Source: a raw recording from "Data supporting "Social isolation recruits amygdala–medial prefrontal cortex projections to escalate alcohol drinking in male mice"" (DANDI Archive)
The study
The authors image neurons of the basolateral amygdala (BLA) or medial prefrontal cortex in male mice, before or during social isolation, and ask how isolation and the amygdala-prefrontal pathway affect alcohol drinking and neural responses to alcohol and social contact.

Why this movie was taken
It is one trial (18 of 30) of one of many recordings, not chosen for what it shows. Freely moving mouse Cohort13b-M1-3, before isolation; prelimbic cortex, one-photon miniscope through a GRIN lens. GCaMP7f brightens when a neuron is active. Left: background-filtered fluorescence. Right: rise above each pixel's 25th percentile in this clip (a difference, not dF/F), so steady brightness is removed. The clip runs 0 to 59.7 s in 200 frames, about 0.3 s apart, each averaging 3 raw frames. A cue light at 9.8 s signals about a minute of access to 15% alcohol and water. BLA axon terminals are stimulated optogenetically in this trial, but light on and off times are not stored. Alcohol licks: 29.6-32.0, 35.5-39.5 and 41.6-41.9 s; water licks: 15.2 and 50.2-52.5 s. Scale not recorded; view may be rotated or mirrored; motion and bleaching uncorrected; behaviour not visible.

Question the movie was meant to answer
Does activity of prelimbic neurons change around the cue, alcohol licks or water licks in a trial with BLA terminal stimulation, and in which cells?

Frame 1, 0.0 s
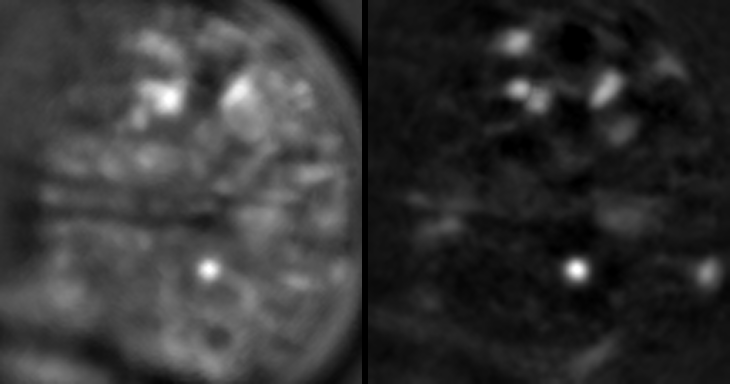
Prelimbic cortex is already active about ten seconds before the cue, but only in a sparse set of cells. Its excitatory pyramidal neurons and local inhibitory interneurons share one circuit. When a neuron fires, calcium enters through voltage-gated channels, binds GCaMP7f and brightens the cell, and the signal outlasts the spikes. In slice work, BLA axons excite prelimbic pyramidal cells directly and inhibit them through local interneurons (PMC4804386), so stimulating their terminals could excite some neurons and, through feedforward inhibition, silence others. The trial asks how that input, the cue and drinking shape this activity.

In the difference view, one compact, isolated cell stands far above its own low level, as do two neighbouring cells, an elongated one, another beyond the pair and one near the lens edge. These cells have probably fired recently, though one frame cannot say how recently. The broad body beside the elongated cell is bright in the filtered view yet shows only a modest rise, so much of its light is steady, from resting calcium or indicator level. Diffuse patches are probably out-of-focus cells or neuropil, and the dark bands crossing the tissue probably blood vessels. Cell type cannot be read here, and this activity cannot be a response to the coming cue or licks.

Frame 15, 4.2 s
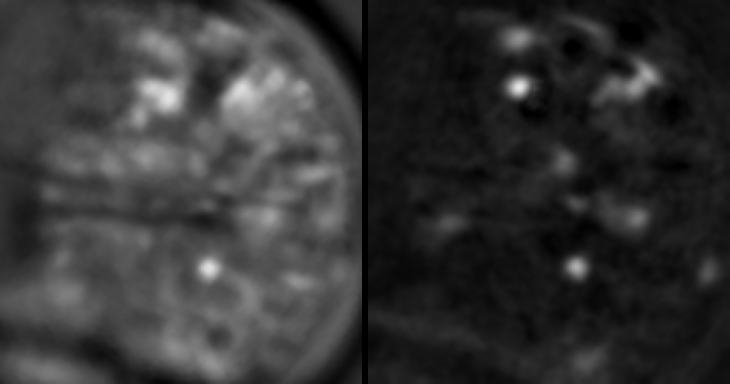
Before the cue, prelimbic neurons take turns being active rather than rising together, as expected of ongoing, sparse cortical firing. A cell beside the vessel brightens within about 1.5 s, then loses roughly half its rise by 4.2 s. Of the neighbouring pair, one cell jumps between 2.1 and 2.7 s and stays bright while its partner sinks to its low level, so the two are separate neurons with independent spike trains. The elongated cell peaks by about 1.5 s and fades, and from 3.6 s tissue beside it lights up, probably other cells; curved streaks nearby reflect slight motion, but too little to make that rise.

The isolated compact cell dims gradually over seconds, more slowly than the vessel-side cell. Its spiking may be tapering, but slow clearing of calcium and indicator could give the same smooth fall, so continued firing cannot be read from it. Opposite changes in adjacent cells argue against a shared brightness artefact, but cannot show that one inhibits the other. Nothing here has the synchrony that would suggest a strong common drive from BLA terminals, whose stimulation time is unknown.

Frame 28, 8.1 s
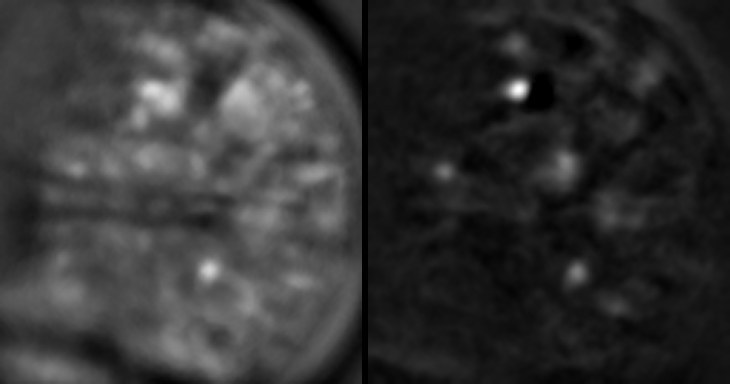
Before the cue, prelimbic activity keeps shifting between cells, and most of those active earlier wind down. One cell of the neighbouring pair holds and even raises its calcium from 4.2 to 8.1 s, while cells that stopped rising have lost half or more of theirs, so it is probably still firing. The isolated cell and the tissue beside the elongated cell keep fading, while a broad central patch strengthens by 4.8 s and persists, perhaps out-of-focus cells or neuropil. A small cell near the vessels brightens mainly at 7.8-8.1 s.

From 4.8 s the partner's place falls below its clip-wide low level, and its body dims steadily in the filtered view too. The tissue moves by well under one pixel of the original recording, far too little to darken a cell this much, so its calcium has really fallen. The dark spot only means that this cell is quieter than its usual level, which is set by the whole clip; inhibition is not shown. No population-wide rise suggests BLA drive.

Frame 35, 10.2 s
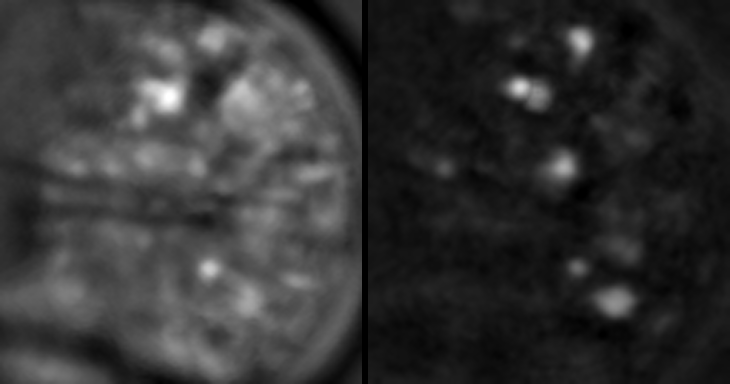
Around the cue, a few scattered prelimbic neurons become active while most of the field does not. A cell beside the dark vessel near the top of the tissue starts to climb by 8.4-8.7 s, so the cue at 9.8 s did not start it. A broad cell beyond the isolated one rises a little near 8 s, then climbs steeply from 9.6-9.9 s to 10.2 s, too close to the cue to say which came first. Both brighten in the filtered view, and a climb over several frames suggests repeated spikes adding calcium. A fainter source beside the broad cell joins by 10.2 s. The cue, BLA input, movement or ongoing firing could recruit these later cells; one trial cannot separate them.

The pair's quieter partner rises steeply from 8.4 s to about 9.3 s, well before the cue, while its neighbour dims only partly. The rise is large in the filtered view and far exceeds what tissue movement could add, so the cell has resumed firing. The central patch becomes more compact and peaks by 9.3 s, making a cell body more likely than neuropil.

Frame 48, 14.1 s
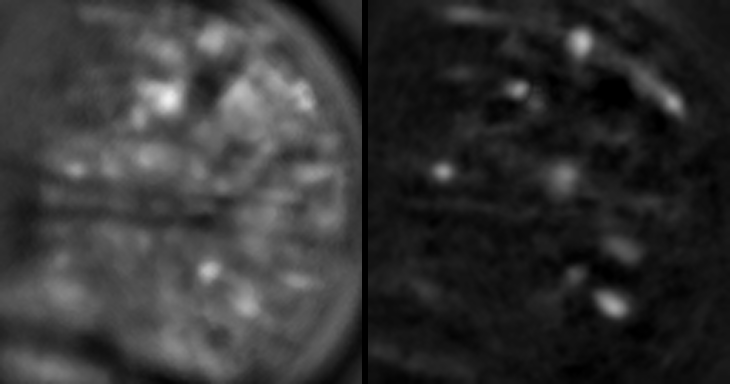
After the cue, prelimbic activity stays sparse, but several further cells join within about three seconds. The top cell beside the dark vessel and the broad cell beyond the isolated one peak around 11 s and decline. A source beside the broad cell is bright by 10.8 s, two small cells in the upper tissue near the margin rise at 11.1-11.4 s, and dim sources in the darker tissue on the far side, away from the lens edge, appear from 10.2 to 12.6 s. These onsets could reflect delayed cue processing, approach, BLA input or ongoing firing; rises come often enough through the trial that this group need not be a cue response. The pair's quieter partner peaks near 11 s and nearly fades by 14.1 s, while its neighbour dims more slowly. A small cell at the far end of the vessel bands rises from 12.6 s and stays bright in both views.

A long streak along the tissue margin rises from 12.9 s and peaks at 14.1 s, brightest at a compact, cell-sized end. The margin barely moves then, so this is probably a newly active neuron, with the rest of the streak a process or blurred neighbours.

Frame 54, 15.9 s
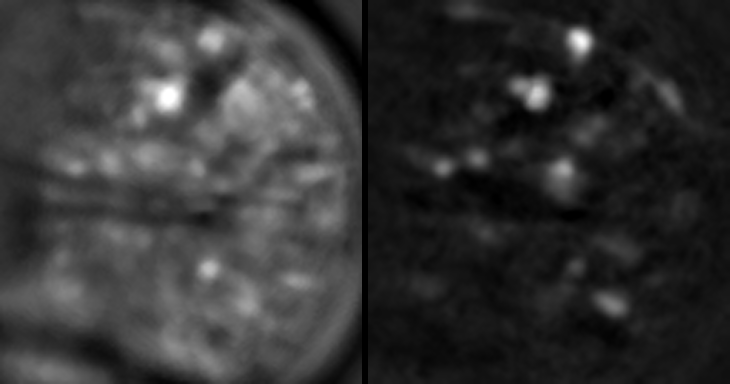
A small group of prelimbic neurons becomes active around the single water lick at 15.2 s, but not all together. A cell next to the small one at the end of the vessel bands emerges by 14.7-15.0 s, as does a diffuse patch above the central one by 15.0 s, so both begin before the recorded lick; approach to the spout or ongoing firing could explain them. The pair's partner, nearly silent at 15.0 s, climbs from 15.3 to 15.9 s and brightens in the filtered view too, so it has probably begun firing repeatedly. The top cell strengthens again, mostly at 15.9 s.

These later rises could follow licking, movement or BLA input; one lick cannot separate them. The central patch gains a compact bright spot by 15.3-15.6 s, probably a cell body over blurred signal. Meanwhile the broad cell beyond the isolated one keeps fading, which argues against a uniform drive. The margin streak also weakens smoothly from its 14.1 s peak, as expected when a brief burst ends and calcium clears.

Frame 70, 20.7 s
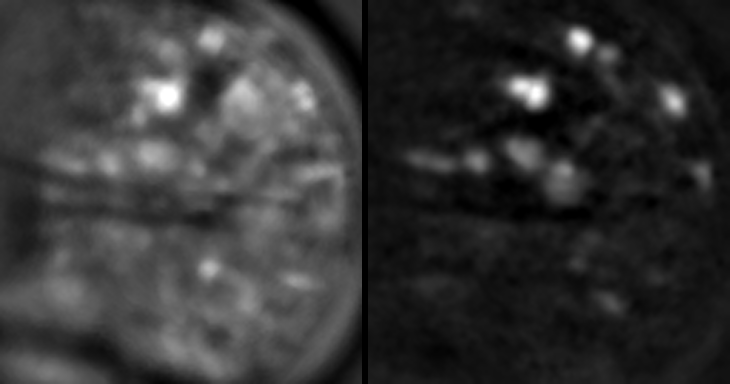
Between the water lick and the first alcohol lick, prelimbic cortex recruits several more neurons while others fall quiet. The top cell and the pair's partner reach new peaks near 18.3 s. A lens-edge spot rises from 18.6 to 19.2 s, then loses about half its signal in two seconds, the time course of a brief burst. A broad cell next to the central patch is faint by 18.9 s and stronger by 20.7 s, and the patch itself rises by 19-20 s. By 19.8 s a small neighbour of the top cell appears, and the margin cell of 14 s strengthens again to a compact body at 20.7 s. A short streak by the vessels grows from 20.1 to 20.7 s; it, too, exceeds what the small tissue movement predicts.

This clustering could reflect shared input, including from BLA terminals, or movement; the stimulation time is unknown and no lick coincides. It remains a subset: the broad cell beyond the isolated one keeps fading. The pair's partner stays high after 18.3 s, probably from continued firing; its neighbour climbs later, by 19.2-20.7 s. The central compact spot fades and returns over a broader glow, supporting separate sources.

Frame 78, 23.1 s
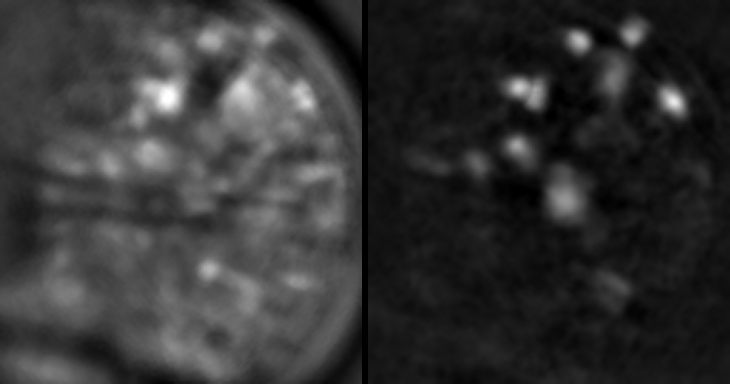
Several seconds before the first alcohol lick, prelimbic activity keeps passing between cells. A cell between the top cell and the tissue margin is only hinted at from 21.6 s, then climbs steeply at 22.8-23.1 s in both views, so it has probably just begun firing repeatedly. Below the top cell's small neighbour, an elongated patch grows from 21.0 to 22.8 s while that neighbour fades; its blurred outline suggests out-of-focus cells or neuropil.

The central patch loses its compact spot by 21.9 s, then brightens at its opposite end by 22.8 s, so it probably holds at least two cells. One end of the broad cell beside it climbs steeply to a peak at 22.2 s, making overlapping sources likely there too. Beyond the vessels, a source beside the fading broad cell of the cue period also appears by 22.8-23.1 s.

The pair's partner dims by 21.6 s, before its neighbour, and the top cell also fades, while the compact cell near the margin stays high. Such staggered turnover does not look like one shared BLA-driven rise. The vessel-side streak and lens-edge spot fade smoothly over seconds, which fits calcium clearing after firing.

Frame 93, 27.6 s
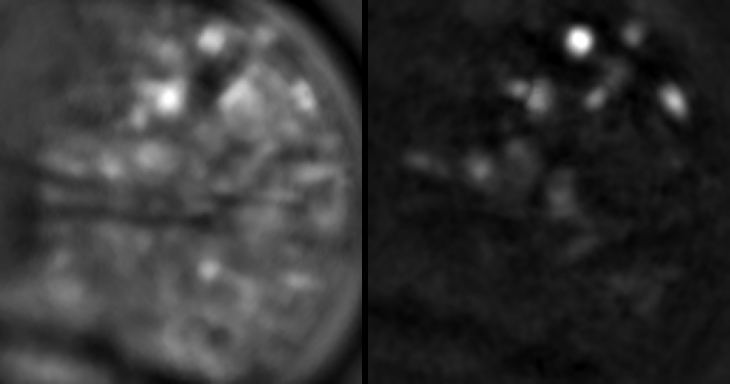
In the seconds before the first alcohol lick, one prelimbic cell becomes strongly active while much of the previously active group winds down. The top cell is moderately bright until about 26.4 s, then climbs to 27.6 s in both views, nearly back to its peak of about 18.3 s, so it has probably started a new run of spikes. This begins about three seconds before the lick at 29.6 s, so it cannot be a response to drinking; approach, anticipation, BLA input or ongoing firing are possible.

The far end of the central patch and a source beyond the vessels peak near 23.5 s, then fade. The broad cell beside the patch and the cell recruited between the top cell and the margin also decline. The compact margin cell peaks around 24.0-25.2 s, then dims. The pair's partner strengthens by 27.0 s as its neighbour fades; tissue movement is too small to account for that change. A small spot below the top cell sharpens only at 27.6 s and may be another cell. These mixed directions do not show a uniform BLA drive.

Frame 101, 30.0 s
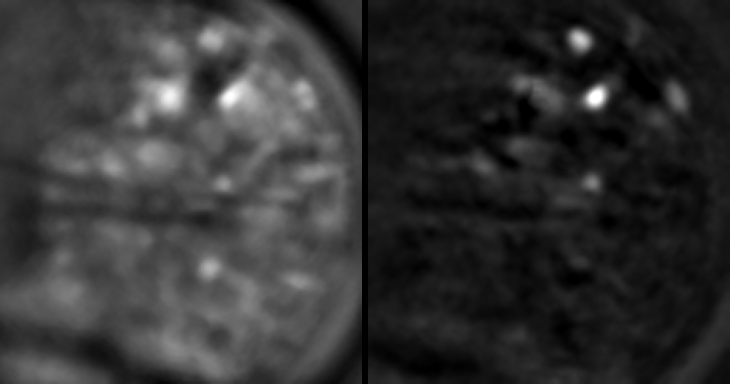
Around the first alcohol lick at 29.6 s, two prelimbic neurons become active while most of those active earlier keep declining. The small spot I noted below the top cell proves to be a compact cell: it is modestly bright from 27.6 s, edges up by 29.1 s, then jumps by 29.7 s and is brighter still at 30.0 s in both views, so it has probably begun a strong run of spikes. A smaller cell beside the vessels, below it, also emerges by 29.7 s. Both show clearly at 29.7 s, when shift-like dark streaks are weak, so displacement is a poor explanation.

The steep rise falls between 29.1 and 29.7 s, too close to the lick to say which came first. Approach, licking, taste or BLA input could contribute.

The top cell dims from about 28.5 s, before drinking, making its earlier burst more likely linked to approach or ongoing firing. The compact margin cell and central patch also fade, so no population-wide drive appears. The streaks at 28.5-29.1 s and 30.0 s probably reflect movement.

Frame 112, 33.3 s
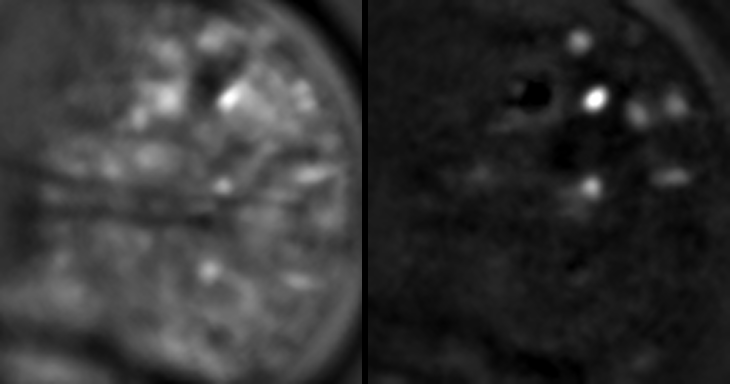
During and just after the first alcohol bout (licks 29.6-32.0 s), a few prelimbic neurons hold high calcium rather than the whole field rising. The compact cell below the top cell peaks near 30.6 s and stays very bright through 33.3 s, losing only a small part of its rise, so it probably keeps firing past the last lick; its activity may accompany licking, but is not confined to it. The small vessel-side cell strengthens in two steps to about 32.7 s, with a blurred glow beside it from 31.2 s that later fades, probably an out-of-focus neighbour or neuropil. The top cell keeps dimming.

As licking ends, others join: an elongated source at the lens edge by 32.1 s, and a cell between the compact cell and the margin cell by 32.7-33.3 s. Taste after-effects, pausing, BLA input or ongoing firing could recruit them.

Across the dark vessel, the pair's partner falls below its low level and shows as a cell-sized dark spot. Its calcium has been sinking smoothly since about 27 s, before the first lick, so the end of drinking did not start the fall. Tissue movement cannot account for it; fading after earlier firing can, and inhibition is unproven.

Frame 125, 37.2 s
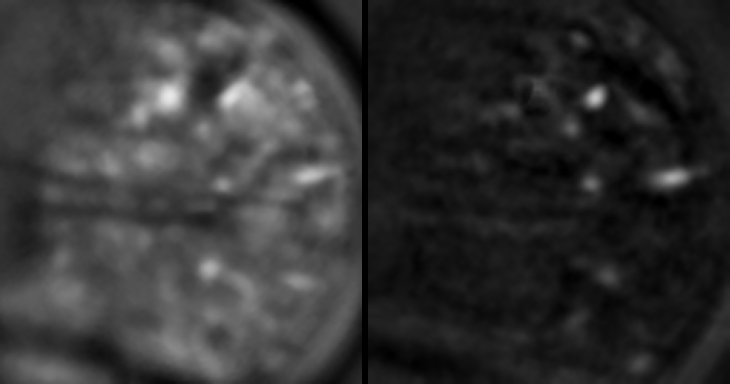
Between alcohol bouts, several prelimbic cells switch on within about a second, before the second bout begins at 35.5 s. At 33.9-34.5 s a lens-edge cell beside the elongated source and the cell near the margin beyond the top cell both brighten. The pair's partner recovers from 33.9 to 35.1 s, a small cell between the compact and vessel-side cells jumps at 35.1-35.4 s, and another margin source climbs from 34.8 s. Approach, BLA input or ongoing firing could recruit them; licking cannot have started them, and this many onsets could still coincide by chance.

The compact cell below the top cell fades steadily from about 34 s and does not rebound once licking resumes, so its earlier burst is unlikely to be a simple response to each lick. The vessel-side cell and the top cell also decline, and the small cell between the compact and vessel-side cells dims during drinking. Faint sources on the other side of the vessels emerge from about 35.4 s.

The elongated lens-edge source strengthens from 36.3 to 37.2 s during licking. The same rise remains after allowing for tissue movement, so its neuron is probably firing, whether or not licking drives it.

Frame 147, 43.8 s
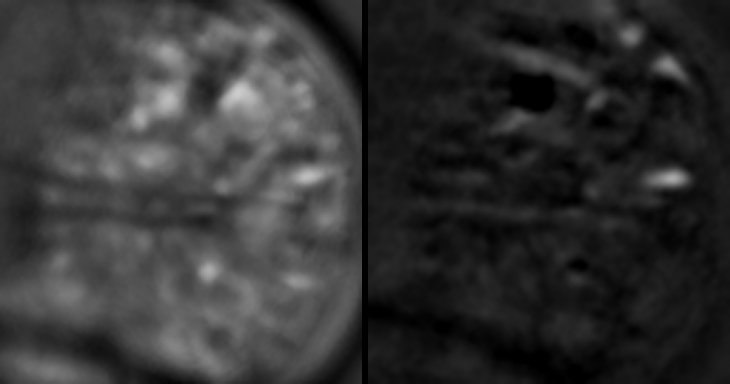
Across the second alcohol bout and the brief licks at 41.6-41.9 s, prelimbic cells change on their own schedules rather than with each lick. The elongated lens-edge source stays bright, steps up to a peak at 40.5-40.8 s between bouts, then declines. The step comes while no lick is recorded, so sustained or renewed firing is likely. The compact cell and vessel-side cell keep fading through drinking.

In the cluster across the dark vessel, the pair's partner brightens slightly at 37.8 s, then sinks smoothly to its lowest level of the trial so far at 43.8 s. Its fall starts while licking continues and runs on through the pause and the brief licks, and it was also low near 8 s with no drinking. It is therefore probably losing calcium after its firing stopped, rather than being switched off as drinking ends. Streaks at 43.8 s show a small tissue movement that can only slightly reshape the dark spot.

Two sources near the margin brighten around the brief licks: the cell beyond the top cell from 41.4 s, and the margin source that was active near 36 s from 42.0-42.3 s. Licking, BLA input or ongoing firing could recruit them, and movement is too small to explain either.

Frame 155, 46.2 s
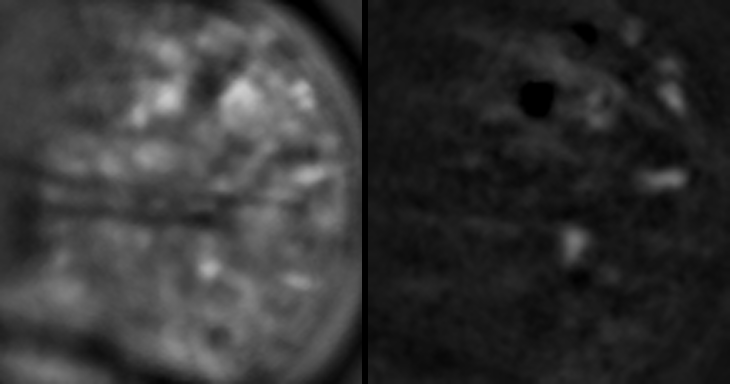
After the brief alcohol licks end at 41.9 s, prelimbic activity again passes to a few cells, with no licking to drive them directly. A source between the vessel bands and the compact bright cell beyond them is faint at 44.7-45.0 s, then climbs to 46.2 s, probably as a neuron fires repeatedly. A small source at the rim of the broad body begins to rise from 45.6 s.

Near the margin, a compact cell emerges by 44.1-44.7 s and strengthens by 45.9 s in both views. It lies where the margin cell fired strongly around 21-25 s, so it is probably the same neuron, active again. Beside it, the wedge-shaped source fades smoothly as calcium would after a burst, so the two are separate cells. The elongated lens-edge source keeps declining.

The pair's partner is at its lowest from 44 to 45.6 s and edges up only at 46.2 s, so its firing has probably stopped for several seconds. Post-drinking state, movement or BLA input could contribute; inhibition remains unproven.

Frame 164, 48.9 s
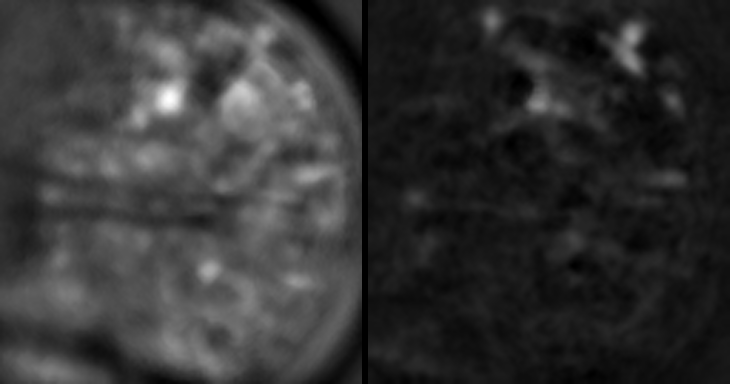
In the seconds before the next water licks (from 50.2 s), the pair's partner resumes firing as the activity that followed drinking winds down. Its dark spot starts breaking up at 47.4 s, and by 48.6-48.9 s the body is clearly brighter in the filtered view, with signal above its low level appearing where the spot had been darkest. Tissue movement can explain only a small part of this climb, although the dark crescent left on one side and streaks along the vessels suggest it shapes the edge. The cell's quiet spell was temporary; what ended it is not shown.

The source at the rim of the broad body peaks near 46.8 s and fades. The cell near the margin beyond the top cell strengthens from 46.8 to 47.7 s, and an adjoining one joins at 48.0-48.6 s, probably a second cell. Beyond the cluster, another emerges at 47.4 s, peaks near 48.0 s and weakens. The source between the vessel bands and the compact bright cell has lost about half its rise since 46.2 s. Water approach, movement or BLA input could contribute, but this staggered turnover shows no uniform drive.

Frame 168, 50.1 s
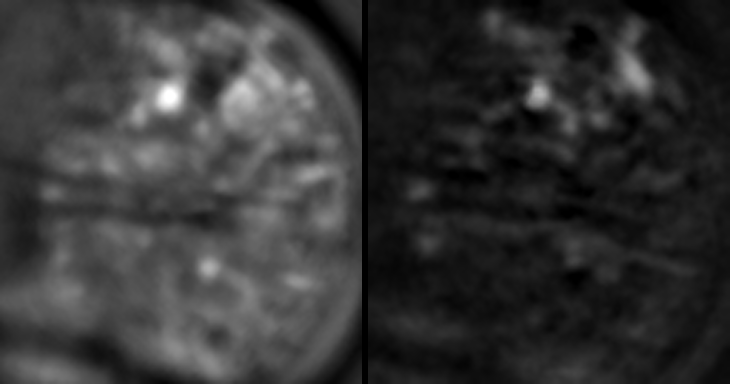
Just before the water licks, prelimbic cortex recruits a few more cells around the bright cluster, while the pair's partner recovers further. That cell climbs to about 49.5 s, holds at 49.8 s, then becomes brighter and rounder at 50.1 s. The tissue moves at 50.1 s, as the alternating bands along the vessels show, but the climb remains after allowing for it, so resumed firing is likely.

Two small sources between the cluster and the neighbouring broad body strengthen by 49.5 s. The one nearer the cluster peaks at about 49.8 s and is also visible in the filtered view. It lies exactly where a small cell jumped just before the second alcohol bout, so it is probably that neuron firing again, before the recorded lick at 50.2 s. Approach, movement or BLA input could recruit it.

Of the adjoining sources near the margin, one fades while the other strengthens and broadens, which fits separate cells. A small source at the far end of the vessel bands also strengthens, but it tracks the movement of those bands and may not be a neuron. Recruitment remains local, with no uniform drive.

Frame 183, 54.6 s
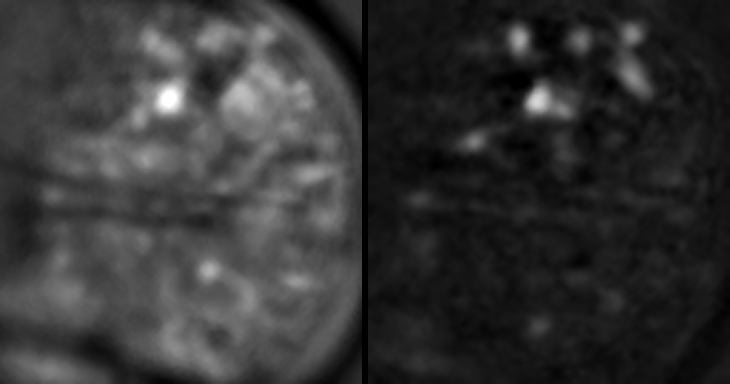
During the water licks (50.2-52.5 s) and just after, prelimbic cortex activates a small, staggered group of cells. The pair's partner stays bright at 51.0 and 52.2 s, when vessel streaks are weak, so it has resumed firing. It dims by 53.1-54.0 s, then rises again. The broad source near the margin jumps to a peak around 51.0 s, then declines while licking continues, so its firing does not simply follow licks. The top cell, nearly silent since the second alcohol bout, brightens from 51.3 to 51.9 s, partway through the licks.

Beyond the cluster, a compact cell strengthens to 52.2 s and stays active past the last lick. A small source toward the vessel bands appears by 52.2 s; another adjoining the pair's partner joins by 52.8-53.1 s, too late to begin with drinking. Licking, pausing, BLA input or ongoing firing could recruit them, without uniform drive.

The small source nearest the cluster that peaked at 49.8 s fades over about two seconds while licking goes on. That smooth fall is what a neuron's calcium does after a brief burst before the licks.

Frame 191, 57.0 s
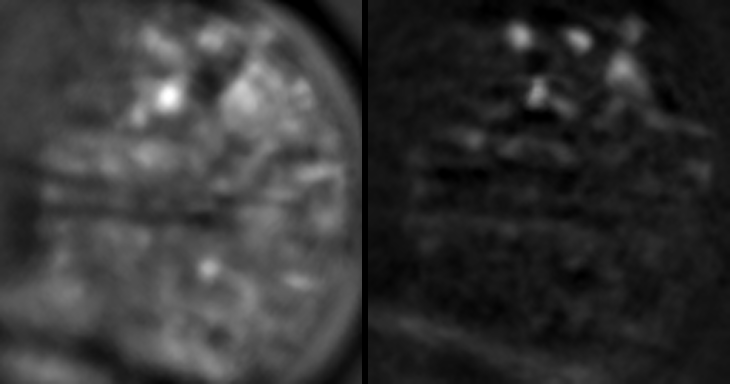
Several seconds after the last water lick (52.5 s), prelimbic activity moves away from the cluster while the top cell strengthens. The pair's partner falls after about 55.8 s in the difference view, and its adjoining source weakens less, so the first cell's firing is probably tapering or over. It is not silent: some signal above its low level remains at 57.0 s.

Between the compact cell beyond the cluster and the margin sources, the top cell climbs from 54.6 to 55.5 s, stays high to 56.1 s and then weakens, with matching brightening in the filtered view. This is the same neuron that was active around the cue and before the first alcohol lick. Repeated spikes starting about two seconds after licking are likely; post-drinking state, movement, BLA input or ongoing firing could drive them. The compact cell changes little and the source toward the vessel bands fades, so there is still no uniform drive.

The elongated margin source brightens and broadens at 56.7-57.0 s. Bands along the vessels show a small movement then, but too little to explain the rise, so a cell there has probably begun firing.

